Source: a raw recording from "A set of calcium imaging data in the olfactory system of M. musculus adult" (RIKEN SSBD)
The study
In vivo two-photon calcium imaging at several stages of the adult mouse olfactory system, comparing activity during nasal airflow and during odors at several dilutions.

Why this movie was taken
It is one trial of a concentration series (amyl acetate 1:900, 1:2700 and 1:8100, ethyl hexanoate 1:2700, and a no-odor blank). This trial is amyl acetate 1:900 (odor and dilution inferred from the file label). The mouse is tracheotomized, with artificial sniffing, one cycle per 0.6 s (inferred). GCaMP3 (brighter when calcium rises) reports mitral/tufted cells of the olfactory bulb, inferred to be dendrites in glomeruli. Both panels show the same 445 x 24 µm strip. Top: gray fluorescence, lightly smoothed. Bottom: dF/F against the mean of 48-53 s, blurred 4 µm: black no change, red +30%, yellow +80%, white +150% or more, blue -25%, cyan -50%. The 206 frames are 0.107 s apart, each the mean of 3 scans, covering 48.0 to 69.9 s of a 73 s recording. Stimulus times are not recorded; onset at about 55 s is inferred from other information on the series, and the end is unknown. There is no breathing trace and no motion or bleaching correction; detector offset was not subtracted. The recording may be uneventful.

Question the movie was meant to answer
Does fluorescence along the strip change around the time of odor delivery, and if so where, when, in which direction and for how long?

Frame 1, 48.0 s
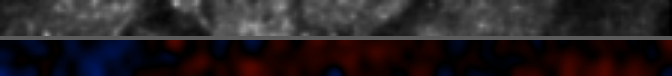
Mitral and tufted cells, the output neurons of the olfactory bulb, are resting here before the odor, with calcium close to its average level. Each typically sends one apical dendrite into a single glomerulus, where its tuft receives glutamate from the axons of sensory neurons sharing one odorant receptor. GCaMP3 reports the calcium that enters these dendrites as they depolarize and spike. The strip probably crosses several glomeruli: broad, finely textured patches of labelled neuropil are separated by dim gaps, which may hold unlabelled juxtaglomerular cells or blood vessels.

Because the mouse breathes through its trachea, artificial sniffing sets the nasal airflow, and the airflow alone can drive sensory neurons mechanically. The trial asks what strong amyl acetate adds to this. Glomeruli tuned to it should gain calcium, while others may lose it through inhibition by periglomerular and short-axon cells.

For now the departures from baseline are weak and patchy. Neuropil at one end sits slightly below its mean, while patches in the middle and toward the other end sit slightly above. This could be spontaneous or sniff-locked activity, but photon noise or slight tissue movement could produce it too, and one frame cannot separate them. No glomerulus stands out as strongly active.

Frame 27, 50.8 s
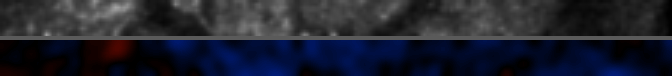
Before the odor, the mitral and tufted dendrites are already active in a steady rhythm, rising and falling once every 0.6 s. That is the inferred artificial sniff period, so each puff of nasal airflow is probably driving sensory axons, whose sensitivity to air pressure is known from other work (PMC8007577). In the end glomerulus calcium swings from about 9% below its mean to 14% above, filling the neuropil and stopping at the dim gap. The middle glomerulus and its next neighbour swing by up to 10% and rise together, mostly while the end glomerulus is falling or low. The second textured patch, further along, hardly moves, by only 1-2%.

Coherence within one patch and repetition every cycle make photon noise, which I raised earlier, an unlikely cause, and isolated spontaneous bursts a poor one. The tissue shows almost no sideways movement at the sniff rate, although a small shift in focus depth could still add to the swings. Any odor response must exceed this moving baseline, which differs in size between glomeruli.

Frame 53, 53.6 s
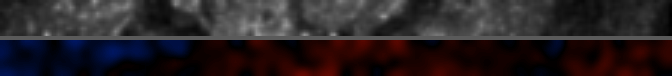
The glomeruli keep following the sniff, with no net gain in calcium before the odor. Over 50.9 to 53.6 s the middle glomerulus peaks every 0.6 s, moving between about 9% below and 7% above its mean, and the glomerulus beyond it peaks at nearly the same moment. The end glomerulus moves between about 8% below and 5% above, but peaks roughly 0.2 s after the middle one, about a third of a cycle later rather than exactly opposite.

Such a fixed lag fits airflow-driven input reaching each set of sister cells at its own sniff phase, perhaps because sensory input, periglomerular inhibition or both differ between glomeruli. The rounded body beside the middle glomerulus swings with it, so its calcium probably shares the same drive. A rhythmic focus shift remains possible, though it would have to act with different timing on neighbouring glomeruli and spare the second patch, which stays within about 2% of its mean.

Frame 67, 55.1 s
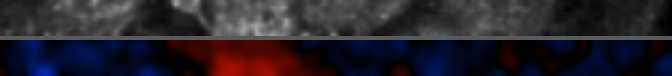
The mitral and tufted dendrites of one middle glomerulus, the one just past the dim gap, have probably begun to respond to amyl acetate. Through 53.7 to 55.0 s every glomerulus still follows the sniff, the middle one swinging between about 9% below and 9% above its mean. It then goes from a trough 7% below at 55.0 s to about 13% above now, within 0.1 s. The size alone only just exceeds earlier peaks, but the timing does not fit the rhythm: at this point of the previous cycle the same glomerulus was still below its mean.

The rise fills this neuropil and largely stops at its borders. The next glomerulus, normally in step with it, is still 2% below its mean, the end glomerulus about 5% below, and the second patch unchanged. Such selectivity, close to the inferred onset, fits sensory axons of one receptor type exciting sister cells, but a single frame cannot exclude one unusually early and strong sniff burst.

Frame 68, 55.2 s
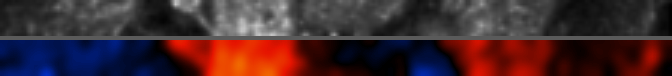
The mitral and tufted dendrites of the middle glomerulus keep gaining calcium, from about 13% to 38% above baseline in 0.1 s. This is several times the earlier sniff swings and is visible as brighter neuropil in the raw fluorescence, so it strengthens the case for an amyl acetate response, though an answer lasting beyond one sniff has yet to be shown. The rounded body beside it rises too, to about 25%.

A second glomerulus, the textured patch that hardly followed the sniff, jumps from its mean to about 18% above. That is far outside its own pre-odor range of about 2%, so it has probably been recruited as well, one reading later. A narrow patch of neuropil at the far edge of the strip gains about 15% at the same moment, perhaps the border of another responding glomerulus. The later start could reflect sensory axons with lower sensitivity or a different sniff phase.

The glomerulus between the two responders stays at baseline and the end glomerulus is about 8% low, no deeper than its ordinary sniff troughs. This patchwork is hard to explain by a uniform focus shift.

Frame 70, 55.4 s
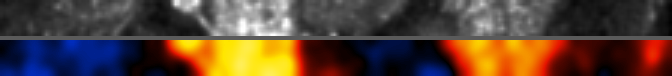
Amyl acetate now appears to be driving at least two glomeruli, each with its own time course. In the middle glomerulus, mitral and tufted dendrites keep loading with calcium, from about 38% to 61% and then 85% above baseline, as expected if spikes arrive faster than calcium is cleared and GCaMP3 sums them. The second glomerulus jumps from 18% to about 56% in 0.1 s, then levels off; one flat step could be a pause between sniff-driven volleys rather than a true plateau.

A bright rounded body in the gap beside the middle glomerulus, with a thin process running toward it, climbs to about 75% along with it. It is probably an external tufted cell joined to that glomerulus by its dendrite, so the activity may reach the soma. The neuropil patch at the far edge of the strip also climbs, to about 25%, so a further glomerulus may lie just outside the view.

The glomerulus between the two responders stays near baseline, and the end glomerulus is about 10% low, at the bottom of its sniff range. Excitation is therefore not spreading from glomerulus to glomerulus, and inhibition has not visibly deepened.

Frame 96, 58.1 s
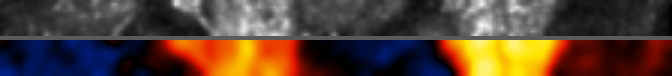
Amyl acetate has now driven two glomeruli across several sniffs, but they encode the odor differently. In the middle glomerulus, mitral and tufted dendrites load almost smoothly to about 127% above baseline by 56.2 s, then decline to about 55% now, with only a small ripple, and the presumed external tufted cell follows, peaking near 100%. The second glomerulus fires a separate burst with every sniff: calcium jumps to about 118% at 55.8 s and then alternates between peaks falling from 120% to near 90% and troughs of roughly 50-80%, 0.6 s apart. Its fall between peaks shows that activity nearly pauses each cycle, so the flat step at 55.4 s was the first such pause.

Sensory adaptation or feedback inhibition probably weakens the middle glomerulus's drive; mitral cells in other work also adapt within seconds of steady odor (PMC5719977).

The glomerulus between the responders, which swung with every sniff before the odor, now barely does so and sits slightly below its mean. Its airflow-driven activity is probably suppressed, as in odor-inhibited glomeruli seen elsewhere (PMC3578271). The end glomerulus keeps its rhythm. The far-edge patch rises to about 40% and fades to 13%. Dim tissue beyond the second glomerulus gains up to 20% each sniff, but it gains as much in a no-odor trial, so this need not be the odor.

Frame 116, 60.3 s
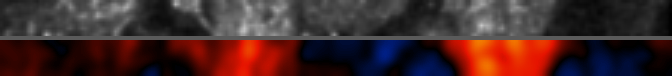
The odor-driven glomeruli keep losing calcium while holding their separate styles of firing. Mitral and tufted dendrites of the middle glomerulus decline from nearly 60% to about 25-40% above baseline with a modest sniff ripple, and the presumed external tufted cell falls with them. The second glomerulus still bursts once per sniff: its peaks shrink from about 88% to 79%, 74% and 73%, and its troughs from about 47% to 38%, where it is now. This reading is therefore a sniff trough on top of slow adaptation, and does not mark odor offset.

The end glomerulus peaks when the second one troughs and is 7-9% low at its peaks, as expected if airflow reaches it at another phase. The dim tissue beyond the second glomerulus follows its neighbour's rhythm but is slightly below baseline at the troughs, so out-of-focus light alone cannot explain it.

The glomerulus between the responders stays a few percent low and nearly without its former rhythm, so its suppression lasts as long as the odor drive does. A rhythmic focus shift would not abolish the rhythm in one glomerulus while its neighbours keep theirs.

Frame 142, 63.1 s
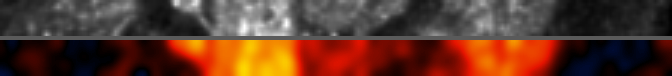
The whole strip changes its pattern of activity at about 61.3 to 61.8 s, probably because the odor ends. The second glomerulus fires its last clear sniff bursts, 67% at 60.6 s and 66% at 61.2 s, then stays at a nearly steady 32-45%. The middle glomerulus sinks to 14% at 61.6 s, then swings once per sniff with growing size, peaking at 46%, 54% and now 62%, with troughs of 17-19%. The presumed external tufted cell swings with it.

The glomerulus between the responders, quiet through the odor, regains its rhythm abruptly at 61.8 s and reaches 20%, above its pre-odor peaks. The end glomerulus peaks at about 26% at 62.1 s, when the middle one is low.

The timing, about 6 s after onset, is shared by other trials: in the no-odor trial the dim tissue beyond the second glomerulus changes only between about 55.5 and 61.3 s, so the stimulus valve probably closes here. Release from odor-evoked inhibition would then unmask a stronger airflow response; responses to odor offset are known in juxtaglomerular neurons (PMC3578271). A uniform focus shift would not end one glomerulus's rhythm while enlarging another's.

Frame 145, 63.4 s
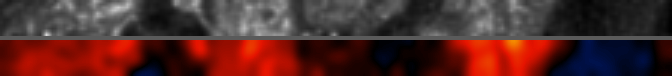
The mitral and tufted dendrites of the middle glomerulus are in the falling half of a sniff cycle. Their calcium drops from about 62% to 25% above baseline in 0.3 s, and the presumed external tufted cell drops with them, to about 14%, without a measurable lag. The in-between glomerulus loses its 20% gain at the same time, so the two are again driven together.

Meanwhile the end glomerulus swings the other way, from 3% to about 23% by 63.3 s, with a slight decline since. One glomerulus rising as another falls within half a sniff suggests airflow driving them at different phases, now with larger swings than before the odor. Released inhibition or odor offset might enlarge these swings, but neither is shown directly.

The second glomerulus slips only from about 43% to 31% and no longer bursts with the sniff, so what it holds is probably residual odor-driven activity. The middle glomerulus's fall corresponds to a rate near 3 per second, within the 1-5 per second reported for indicators of this kind (PMC4630588), so focus movement is not needed to explain it.

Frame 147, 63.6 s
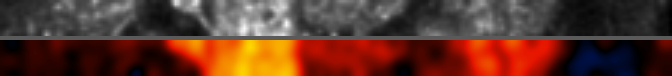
The mitral and tufted dendrites of the middle glomerulus fire again at once, with calcium climbing from about 25% to 44% and then 62% above baseline in 0.2 s. This peak follows the one near 63.1 s by about one 0.6 s sniff and matches it in size. Each airflow cycle therefore seems to bring a full-strength burst to this glomerulus, although residual odor could be part of the drive.

The presumed external tufted cell rises with it, to about 44%. The in-between glomerulus regains about 19%, again in step with the middle one. The end glomerulus drops from 20% to about 5%, completing the reversal seen at 63.3 s and supporting a different sniff phase. A uniform focus shift would not readily explain opposite signs. The second glomerulus stays near 32%, with almost no modulation by the sniff.

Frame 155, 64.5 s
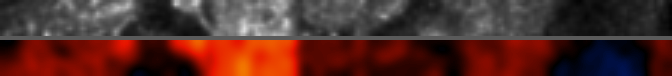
The mitral and tufted dendrites of the middle glomerulus are firing once per cycle of a steady rhythm. Their calcium holds near 62% until 63.7 s, drops to about 31% at 64.05 s, climbs to 65% by 64.3 s and is now falling through roughly 40%. Peak after peak 0.6 s apart matches the inferred sniff and makes chance bursts unlikely. The presumed external tufted cell and the in-between glomerulus rise and fall with it.

The end glomerulus runs nearly opposite: 17-18% high as the middle one falls to its trough, at baseline near its peak and about 15% high again now. Airflow probably excites the two at different sniff phases. Their swings are about twice those before the odor for the middle glomerulus and somewhat larger for the end one, so the same airflow now evokes more calcium.

The second glomerulus instead steps down from about 32% to 15%, mostly after 64.0 s, and does not recover with the rhythm. Its odor-driven activity is probably fading through odor clearance. This loss, spread over many sniffs, is much slower than the indicator's own decay.

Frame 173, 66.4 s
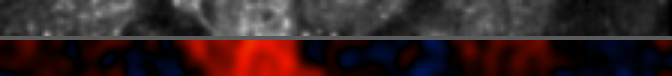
The mitral and tufted dendrites of the middle glomerulus keep their once-per-sniff rhythm, probably because each airflow cycle brings a fresh volley from their sensory axons. Their calcium alternates between peaks of about 60% above baseline, at 64.9, 65.4 and 66.1 s, and troughs steady at 25-28%. A level that never reaches baseline suggests residual drive, incomplete calcium clearance between bursts, or both. The presumed external tufted cell and in-between glomerulus stay in step.

The end glomerulus remains nearly opposite, but its level falls: its peaks shrink from about 14% to 11%, 8% and 6%, and at the middle's last two peaks it is 5-6% low. Its swing is close to its pre-odor size again, so the extra drive that raised it after about 61.5 s is probably waning.

The second glomerulus drifts from about 18% to 7%. Slight rises near 65.3 and 66.2 s suggest it may follow the rhythm weakly, softening my statement that it does not.

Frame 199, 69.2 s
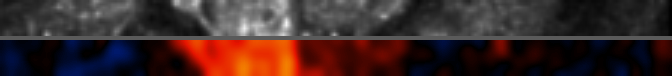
The mitral and tufted dendrites of the middle glomerulus remain in their sniff-locked rhythm, slightly weaker than before. Their calcium still peaks every 0.6 s, at about 55% near 66.7 and 67.3 s, 50% at 67.9 s and 46-49% by 68.5-69.1 s, with troughs falling from about 21% to 16%. Peaks and troughs sink together, so the underlying elevation is decaying while each sniff still brings a nearly full burst. The presumed external tufted cell rises and falls with it, and the in-between glomerulus swings between baseline and about 15%, still more than before the odor.

The end glomerulus falls to 8-10% below its mean near the middle's peaks and regains only 1-5% above it near the troughs, which is about its pre-odor range; its extra drive is over. The second glomerulus falls from about 9% to near baseline by 68.2 s and barely recovers, so its odor-evoked activity is essentially over, some 13 s after the inferred onset. The middle glomerulus stays above its pre-odor range, through residual odor or strengthened airflow drive; this trial cannot separate them.

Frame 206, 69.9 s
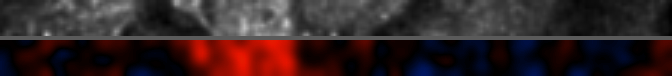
The mitral and tufted dendrites of the middle glomerulus complete one more sniff-length cycle: calcium falls from about 41% to 18% above baseline at 69.4 s, returns to 46% at 69.7 s and is falling through roughly 24% now. The rhythm has not slowed, and it is still about twice its pre-odor size. The presumed external tufted cell follows, and the in-between glomerulus does so more weakly, between baseline and 13%.

The end glomerulus still runs nearly opposite, about 9% low close to the middle's peak and barely above baseline near its troughs, much as before the odor. Different airflow phases remain the likely cause. Losing about half the signal in 0.2 s is brisk but compatible with the decay rates reported for indicators of this kind (PMC4630588), so a focus shift is possible without being required.

The second glomerulus stays at baseline, its odor response over. The middle one ends still elevated, about 30% above baseline on average over the cycle, so its full recovery lies outside this record.

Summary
Mitral and tufted cells extend apical dendrites into glomeruli, where sensory axons sharing one receptor excite them; GCaMP3 reports the resulting calcium. From 48 to 55 s most glomeruli swing by about 5-14% every 0.6 s, probably following artificial sniffs, the end glomerulus about 0.2 s behind the middle one. Dendrites of the middle glomerulus begin gaining calcium at 55.1 s and a second glomerulus follows at 55.2 s.

They then diverge. The middle glomerulus loads almost smoothly to about 127% at 56.2 s and declines to 14% at 61.6 s. The second bursts with every sniff, its peaks falling from 120% to 66%. The glomerulus between them loses its sniff rhythm and sits slightly low. At about 61.5 s, probably odor offset, everything switches: the second stops bursting and fades to baseline by 68.2 s, the middle one swings strongly with each sniff up to about 65%, and the in-between glomerulus regains a larger rhythm. Adaptation or feedback inhibition may explain the early decline; released inhibition may explain the rebound. At 69.9 s only the middle glomerulus remains clearly raised, by about 30% on average.

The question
Yes. Fluorescence rises in two glomeruli, and briefly in a patch at the far edge, from 55.1-55.2 s. The odor period probably ends near 61.5 s; the second glomerulus stays raised for about 13 s and the middle one beyond the record. The in-between glomerulus is weakly suppressed, by up to about 5%, with its rhythm cut to about a third; its rhythm is not lost in the no-odor trial. That blank trial shows no rise in the middle or second glomerulus, so their responses and the middle's late rhythm depend on the odor. The dim tissue beyond the second glomerulus rises in the blank too, so its gain cannot be credited to amyl acetate. Weaker labelled dilutions give responses at least as large, so strength is not simply graded here. Frames at 55.4 and 58.1 s show where calcium rises, 63.1 s the later rhythm, and 69.9 s the unequal recovery. Valve times, a breathing trace and focus control are still missing.

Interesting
1. The middle glomerulus declines during the odor, then swings about twice as strongly with each sniff as before it. This could be release from inhibition, residual odor or strengthened airflow drive. The change is clear and absent from the blank; its cause is uncertain. Record odor and airflow timing, vary odor duration, pause airflow, and repeat with local GABA receptor block.

2. The in-between glomerulus loses its sniff rhythm only while odor is probably present, then rebounds at about 61.8 s. Inhibition through periglomerular or short-axon cells could do this, and odor-inhibited glomeruli are known (PMC3578271). I am confident of the change, which recurs in the other odor trials, less so of the mechanism. Compare sensory-axon and mitral calcium in this glomerulus, with and without GABA receptor block.

3. A rounded body beside the middle glomerulus, with a process toward it, follows its calcium throughout. It is probably an external tufted cell; the covariation is clear, but identity and connection are moderately certain, and out-of-focus light could contribute. Trace it in a z-stack, fill it with dye, or record from it while imaging the glomerulus.

